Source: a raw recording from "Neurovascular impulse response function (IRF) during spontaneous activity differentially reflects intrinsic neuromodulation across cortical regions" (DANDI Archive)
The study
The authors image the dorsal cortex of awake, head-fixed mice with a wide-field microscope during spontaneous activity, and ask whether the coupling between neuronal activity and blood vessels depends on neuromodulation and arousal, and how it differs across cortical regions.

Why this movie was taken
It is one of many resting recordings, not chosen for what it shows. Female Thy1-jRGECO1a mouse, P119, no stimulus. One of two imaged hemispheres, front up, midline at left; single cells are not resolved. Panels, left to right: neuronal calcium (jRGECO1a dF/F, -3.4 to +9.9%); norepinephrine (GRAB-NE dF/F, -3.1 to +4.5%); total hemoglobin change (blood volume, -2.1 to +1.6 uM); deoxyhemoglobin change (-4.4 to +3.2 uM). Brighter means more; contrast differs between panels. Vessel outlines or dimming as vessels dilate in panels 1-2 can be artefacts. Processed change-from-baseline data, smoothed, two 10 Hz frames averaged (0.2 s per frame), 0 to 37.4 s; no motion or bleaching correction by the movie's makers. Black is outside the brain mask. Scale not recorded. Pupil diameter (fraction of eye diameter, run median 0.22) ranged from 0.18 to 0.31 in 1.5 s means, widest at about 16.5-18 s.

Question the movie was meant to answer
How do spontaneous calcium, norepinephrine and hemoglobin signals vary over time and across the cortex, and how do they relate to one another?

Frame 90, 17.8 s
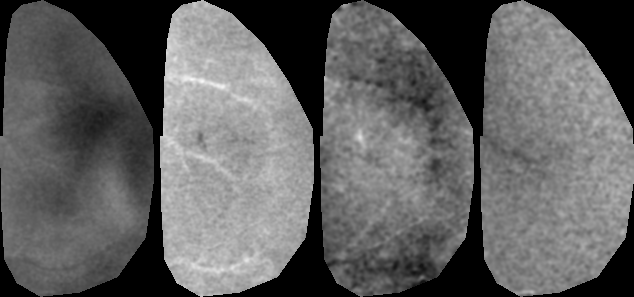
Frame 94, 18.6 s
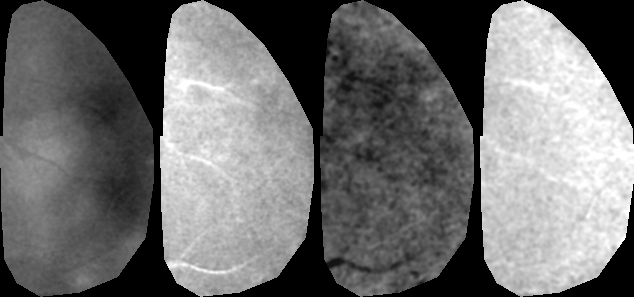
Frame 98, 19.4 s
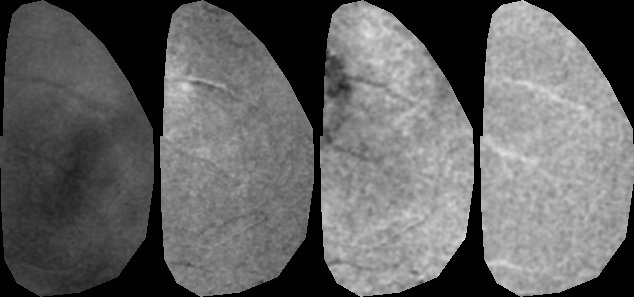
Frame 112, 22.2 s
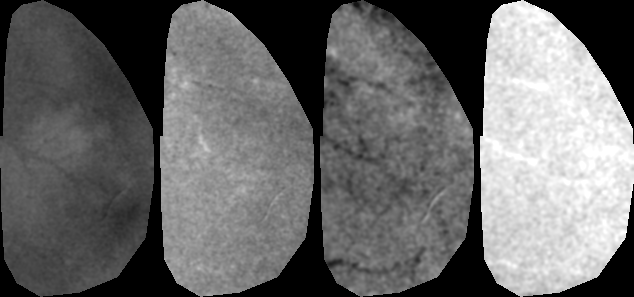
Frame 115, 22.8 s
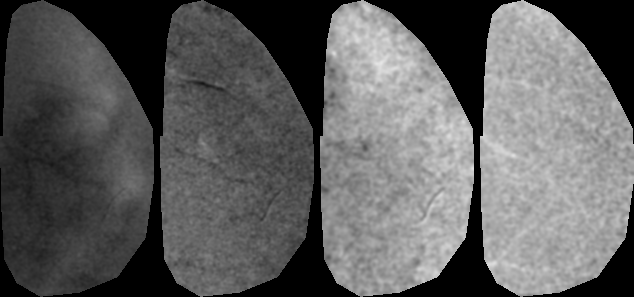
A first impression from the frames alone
A single arteriole segment overfills, then stays emptied for about five seconds while neighbours refill. Seen: a short segment is filled and dims GRAB-NE at 17.0-18.0 s, then at the same place stands out as a bright mark in GRAB-NE from about 20.8 s through 25.6 s, with a blood-poor branch there at 24.4 s. The mark persists through the hemisphere-wide refilling at 22.8 s. A similar small mark appears near that site at 7.4-8.4 s, a few seconds after the 3.2 s hyperemia. Established: blood absorption dims the sensor, so brightening here reports lost blood rather than norepinephrine. Inference: this segment has a slow post-dilation constriction that its neighbours lack, and it could be the vessel-level origin of the regional undershoot. A focus change or imperfect hemoglobin correction could contribute.

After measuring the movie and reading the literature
One artery stretch emptied longer than its neighbours
In one mouse, a short stretch of a surface brain vessel filled strongly and then held less blood than its neighbours for about eight seconds, and the same stretch emptied again in a second recording, but other vessels emptied about as often and the cause is untested.

What came out against a strong reading comes first. In both clips of this mouse, emptying events at the segment are no more frequent than at many other vessel points: 20 other sites in the main clip and 14 in the second reach the segment's median count. In the second clip its durations are ordinary too. A variance scan did not single it out. The idea of a fixed contractile hotspot is therefore not supported. Diameter and flow, which any constriction claim needs, could not be measured.

What is seen is real. In medial-central cortex a stretch about 26 pixels long fills at 17-18.4 s and then holds less blood than its flanks from 20.2 to 28.2 s. It was lower than all seven measured neighbours in all five windows compared. Its longest emptied run, 6.6 s by the stricter detector, exceeds all 546 other vessel points in the clip. GRAB-NE mirrors it (r = -0.92) because haemoglobin absorbs light. The profile is single-lobed, unlike a shifted edge, though a weak correlation with an edge-motion measure remains. Neighbours are also slightly below baseline, so their refilling is relative.

Is it a slow constriction after over-dilation? The main clip is partly in favour: the two long emptyings follow high local volume, and the segment's own prior filling exceeds time-shifted controls. But this rests on four onsets, and two lack high local volume beforehand. In the second clip nine onsets show no such relation. Hemispheric GRAB-NE rose before all four main onsets, which could mean norepinephrine-linked constriction or simply less absorption; it did not repeat. I therefore cannot tell, and favour ordinary local vasomotion with one long event. The arteriole identity and any muscle contraction are inferred. There is no evidence that this segment is the origin of the regional undershoot.

Data handling: smoothing and pairwise averaging would blur, not create, an 8 s change at one vessel. Haemoglobin correction explains why the sensor panel shows vessels at all, and it shares light measurements with the HbT panel. The excerpts are 37 s of a 10-minute run, and values are changes from an unseen baseline, so an unusual moment could look like a property of the vessel.

The nearest paper opened, PMC10942987, already reports poorly coordinated vasomotion along pial arterioles in anaesthetised mice; PMC9481242 shows that constriction can stay local. What remains new is one awake example of a long emptied stretch. The claim covers one vessel, one mouse and two clips. Measuring this stretch through the full runs, with two-photon diameter, would decide it.

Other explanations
Slow post-dilation constriction (first reader): about 25%. For: in the main movie the two long emptyings (5.4 and 20.2 s) are the two that follow high flank volume, and the segment's own filling before the four onsets exceeds all time-shifted sets (0.20 against 0.07 uM, P < 0.01; n = 4 onsets). Against: 2 of 4 onsets lack it, flank filling overall is not above chance (P = 0.32), and rec_16124023 shows no such relation in 9 onsets. There is no test of, or support for, it being the origin of a regional undershoot.
Norepinephrine-linked constriction: about 7%. For: hemispheric GRAB-NE rose in the second before all 4 main onsets (mean +1.13%, P = 0.01; post hoc). Against: absent in rec_16124023 (9 onsets, P = 0.39), and falling blood volume brightens this sensor, so the rise may be optical.
Passive pressure shifts between two arterial territories: about 8%; untested, from layout only.
Motion, focus or correction artefact: about 5%. Single-lobed profiles and an 8 s duration speak against it; a weak motion correlation remains. HbT and the NE correction share reflectance data, so agreement of the two is not independent proof.

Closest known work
PMC10942987 (opened, selected passages) is the nearest. Same: spontaneous vasomotion of mouse pial arterioles, coordinated (R at least 0.3) over only 17.5-27.5 um along the vessel. Differs: anaesthetised and at micrometre scale. What is left as new is one awake example, in blood volume, of a stretch staying emptied about 8 s while connected branches change less.
PMC9481242 (opened, selected passages): highly localised, non-propagating pial constriction. Differs: optogenetically triggered.
PMC7693336 (opened, selected passages): awake mice, roughly 0.1 Hz arteriolar oscillations, positive correlation within connected vessels. Differs: no departing segment in the passages read.
PMC4188025 (search abstract only, not opened): irregular contractions in most ear arterioles of conscious mice.
PMC12096159 (search abstract only, not opened): arteriolar vasomotion in an amyloidosis mouse model.

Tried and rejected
Contractile hotspot: rejected as a claim, because emptying counts are ordinary among vessel points in both clips.
'No preceding hyperaemia': my earlier wording was too strong. Flank volume was above its 90th percentile in the prior 3 s for 2 of 4 main onsets and 4 of 9 in rec_16124023, against 30% and 39% of all times, so no clear excess.
Residual-variance scan: segment not exceptional. Cross-mouse event detector: contaminated by vein edges and whole-vessel events.
Motion: not supported.
Could not be run: diameter, flow, full 10-minute runs, arousal in rec_16124023 (pupil and whisking traces constant), and whether the two same-mouse clips are from different days.

